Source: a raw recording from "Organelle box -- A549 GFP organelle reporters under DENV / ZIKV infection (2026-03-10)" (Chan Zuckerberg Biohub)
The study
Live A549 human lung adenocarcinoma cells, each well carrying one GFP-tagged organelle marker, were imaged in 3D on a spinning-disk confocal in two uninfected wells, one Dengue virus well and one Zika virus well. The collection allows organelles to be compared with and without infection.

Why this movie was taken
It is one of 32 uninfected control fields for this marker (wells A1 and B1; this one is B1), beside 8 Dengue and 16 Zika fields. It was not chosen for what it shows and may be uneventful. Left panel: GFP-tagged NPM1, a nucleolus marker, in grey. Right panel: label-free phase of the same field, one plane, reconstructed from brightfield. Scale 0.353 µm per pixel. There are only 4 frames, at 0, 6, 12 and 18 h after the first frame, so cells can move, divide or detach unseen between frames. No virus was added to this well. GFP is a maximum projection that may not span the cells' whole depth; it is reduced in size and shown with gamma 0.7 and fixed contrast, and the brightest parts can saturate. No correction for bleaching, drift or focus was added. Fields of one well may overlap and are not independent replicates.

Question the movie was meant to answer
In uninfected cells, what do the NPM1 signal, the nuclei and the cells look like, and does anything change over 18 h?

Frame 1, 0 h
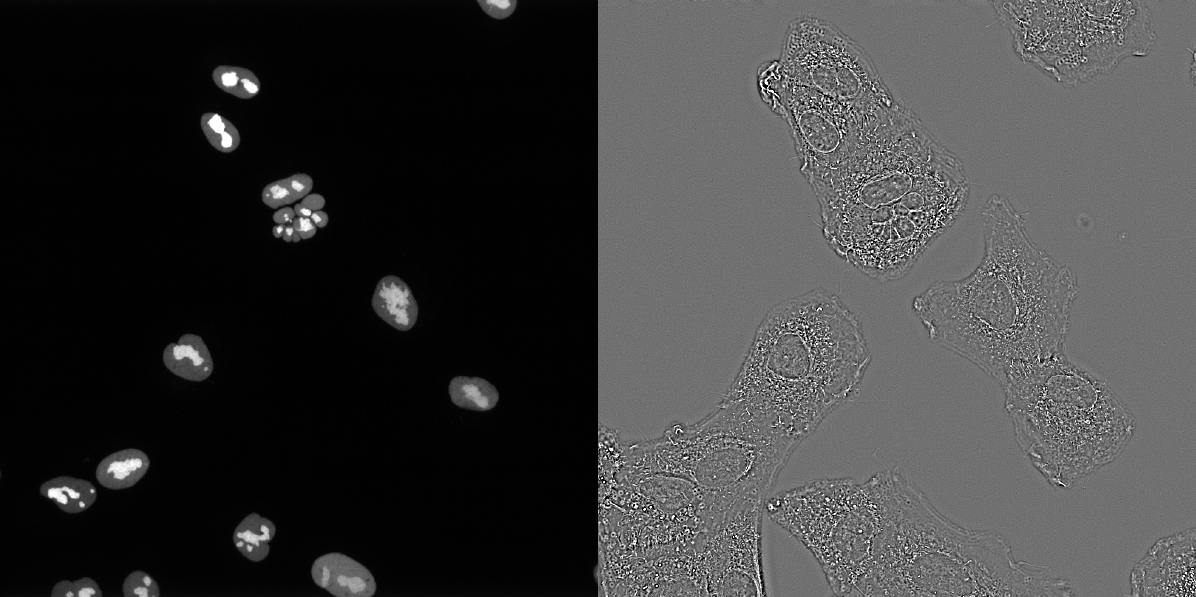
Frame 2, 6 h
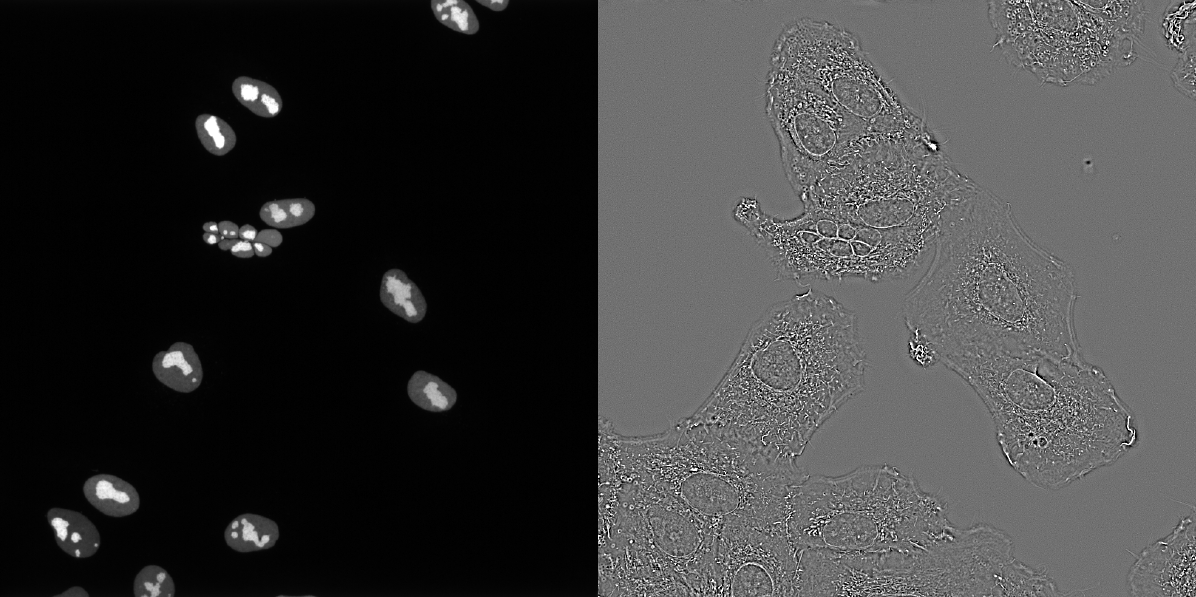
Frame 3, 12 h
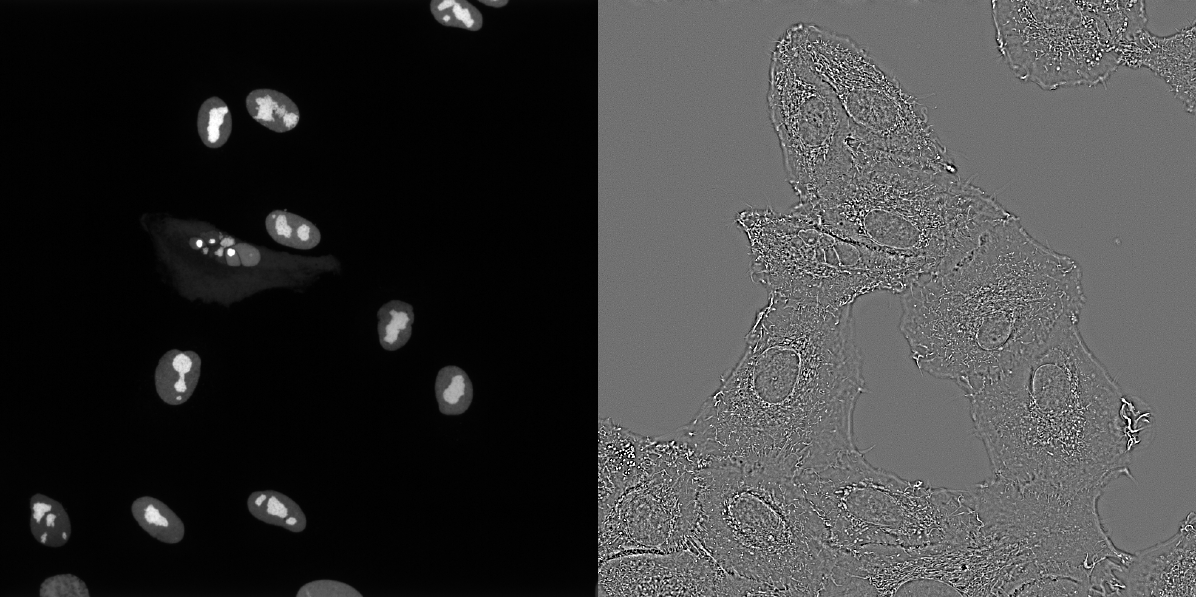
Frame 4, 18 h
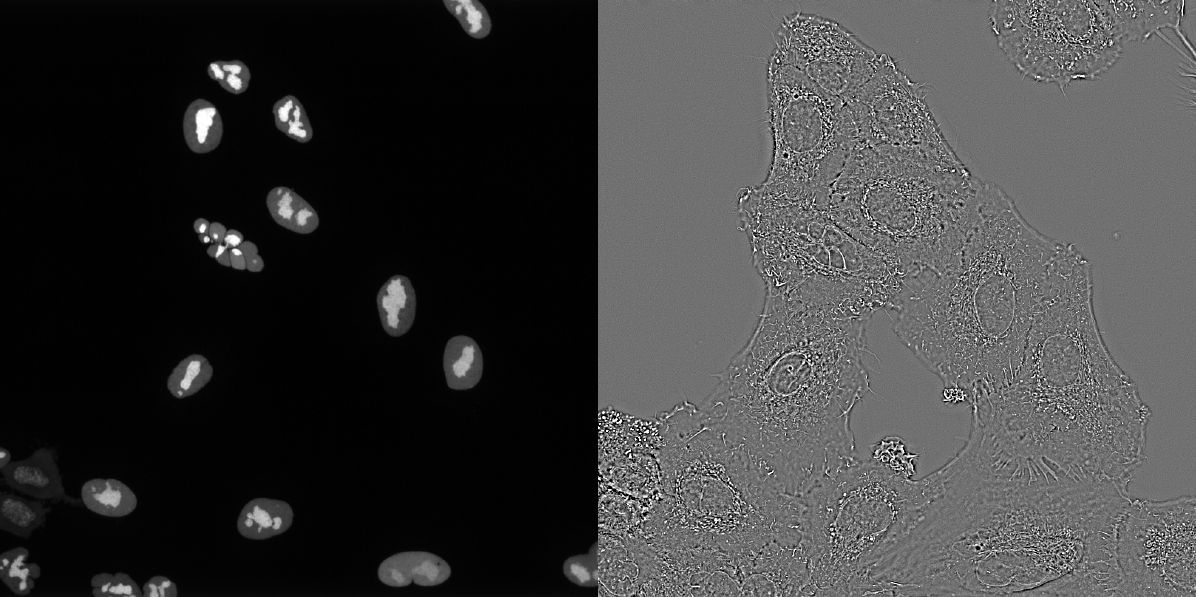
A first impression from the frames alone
Two classes of nucleoli during the leak: some shrink or dim, others stay bright and compact. Seen: at 12 h a few small, rounded foci remain very bright, some of them in lobes with depleted nucleoplasm, while larger nucleoli from 6 h are much smaller or dimmer. By 18 h large, bright nucleoli are back. Known: granular-component NPM1 exchanges with the nucleoplasm, so losing the dilute pool should dissolve it. Inference: resistant foci may be held by more rRNA or other binding sites, have slower exchange, or sit in lobes that ruptured later. The leak may act as a natural dilution experiment on nucleolar condensates.

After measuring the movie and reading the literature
Leaky nucleus: nucleoli dim unequally, then brighten again
In one uninfected cell whose nucleus is split into lobes, the nucleolar protein NPM1 appeared in the cytoplasm at 12 h; three of six tracked nucleoli, in the emptiest lobes, dimmed while three stayed bright, and by 18 h all six were bright, though two held only about half their earlier signal.

What could not be tested comes first: nuclear rupture itself, NPM1 exchange and true 3D amounts. The files hold projections, some clipped, six hours apart, with no envelope or import marker. Everything below comes from one cell at one time point.

That cell, in an uninfected well, has a nucleus split into about nine lobes. At 0, 6 and 18 h NPM1 is confined to them; at 12 h a faint signal fills the whole cell. The lobes keep their arrangement, and a similarity fit supports one labelling of seven landmarks in each interval, so nucleoli can be compared with themselves.

The observation holds. At 12 h three of six nucleoli stay bright in peak (A, C, F) and three fall to about 0.4-0.6 of their 6 h peak (B, D, E). B and E lose 77-85% of integrated signal and D 36-50%. C is the weak point: it loses almost nothing by one method and about 45% by another, much as D does. A and F are clipped. By 18 h all six are bright, but B and E hold only about half of their 6 h amount. A steady neighbouring nucleus and a gamma test argue against bleaching, focus or display as the cause; the projection may still distort amounts.

The two-class reading is weaker. Nucleoplasm at 12 h is graded between lobes and focus peak follows it (rho 0.93, p 0.011, six lobes; 0.90, p 0.04, without the intact lobe F). The same measure shows no relation at 6 or 18 h. This favours unequal leakage or resealing of lobes. It is not simply intact against ruptured, since A and C are bright in depleted lobes. A nucleolus that binds NPM1 tightly and saturably, emptying late or refilling first, would give both facts; that is inference. Intrinsic differences are not excluded.

Mitotic exit is less likely because the lobes persist and two keep their nucleoplasm. Published ruptures often recover in about an hour, so 12 h may show loss or refilling.

It does not repeat: 0 of 5 other movies has a comparable lobed cell, although 4 of 5 have cells with cytoplasmic NPM1. In the Zika pair nucleoli were brighter, not dimmer, in the leak-like frame, and in another cell about unchanged; their nucleoplasm was not depleted and their identity is uncertain. So no rule beyond this cell is claimed.

The record has no paper. Transient rupture with recovery is known (PMC4962089). What remains new is unequal NPM1 loss among nucleoli of one leaking nucleus, which I did not find in print.

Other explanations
1. Two intrinsic classes (binding sites, exchange): about 15%. For: C (nucleoplasm 0.10) and E (0.08) differ little in nucleoplasm but peak at 0.92 and 0.60. Against: brightness is ordered by lobe nucleoplasm, B, D and E brighten again by 18 h, and C's integrated loss can equal D's. Untested: FRAP, rRNA labelling.
2. Lobes ruptured or resealed at different times: not separable from the best explanation; counted within it.
3. Mitosis or mitotic exit: about 10%. For: daughter-like pairs with cytoplasmic NPM1 here at 18 h and in other movies. Against: same lobe arrangement at 6, 12, 18 h, one flat cell, F and G keep their nucleoplasm.
4. Nucleolar stress or early death: about 5%. Against: bright again at 18 h, uneven loss among lobes.
5. Projection, focus, saturation, gamma as sole cause: about 5%. Against: steady neighbour, gamma test, cytoplasmic signal. Limits: the projection may miss part of some lobes and mixes nucleoplasm with cytoplasm above and below; clipping hides A and F.

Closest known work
PMC4962089, nearest that I opened (keyword passages): spontaneous interphase ruptures in lamin A/C-deficient cells; NLS reporter leaks and recovers, mean half-time 54 ± 44 min, fast and slow populations. Same: transient leak with variable recovery. Differs: NLS reporter and whole nuclei; the passages returned do not describe NPM1 in the nucleoli of separate lobes. What is left as new: the nucleolus-by-nucleolus difference within one leaking nucleus.
PMC4786410 (opened, keyword passages in Methods; abstract): NPM1 integrates in nucleoli by binding R-motif proteins and rRNA. Same: mechanism for a bound pool. Differs: no rupture in what I read.
PMC11445188 (opened; abstract): pipeline for nuclear and micronuclear rupture and repair; no match for nucleol, lobe or NPM1.
PMC13672370 (opening read; the keyword search returned no match): mitotic slippage gives deformed nuclei, a possible origin of lobes; no leak in what I read.
PMC8657813, PMC9617480 (not opened, abstracts): rupture repair. PMC6879204 (not opened, abstract): nucleolar dynamics.

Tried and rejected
First cell total at 12 h (1,140) included a neighbouring nucleus; redone without it (636). Half-maximum segmentation failed for body G at 6 h (area 1,119 px), not used. Two sharp classes: rejected for a graded relation. Ring-halo artefact: tested by repeating the measure at 6 and 18 h, no relation there. With the ring median instead of the 85th percentile the 12 h relation is weaker (0.88, p 0.02; without F 0.87, p 0.05). Leak-like cells elsewhere as replicates: measured, not supportive, identity uncertain; the 18 h-field Zika pair merged into one mask at 12 h and could not be split. The screen misses touching nuclei.

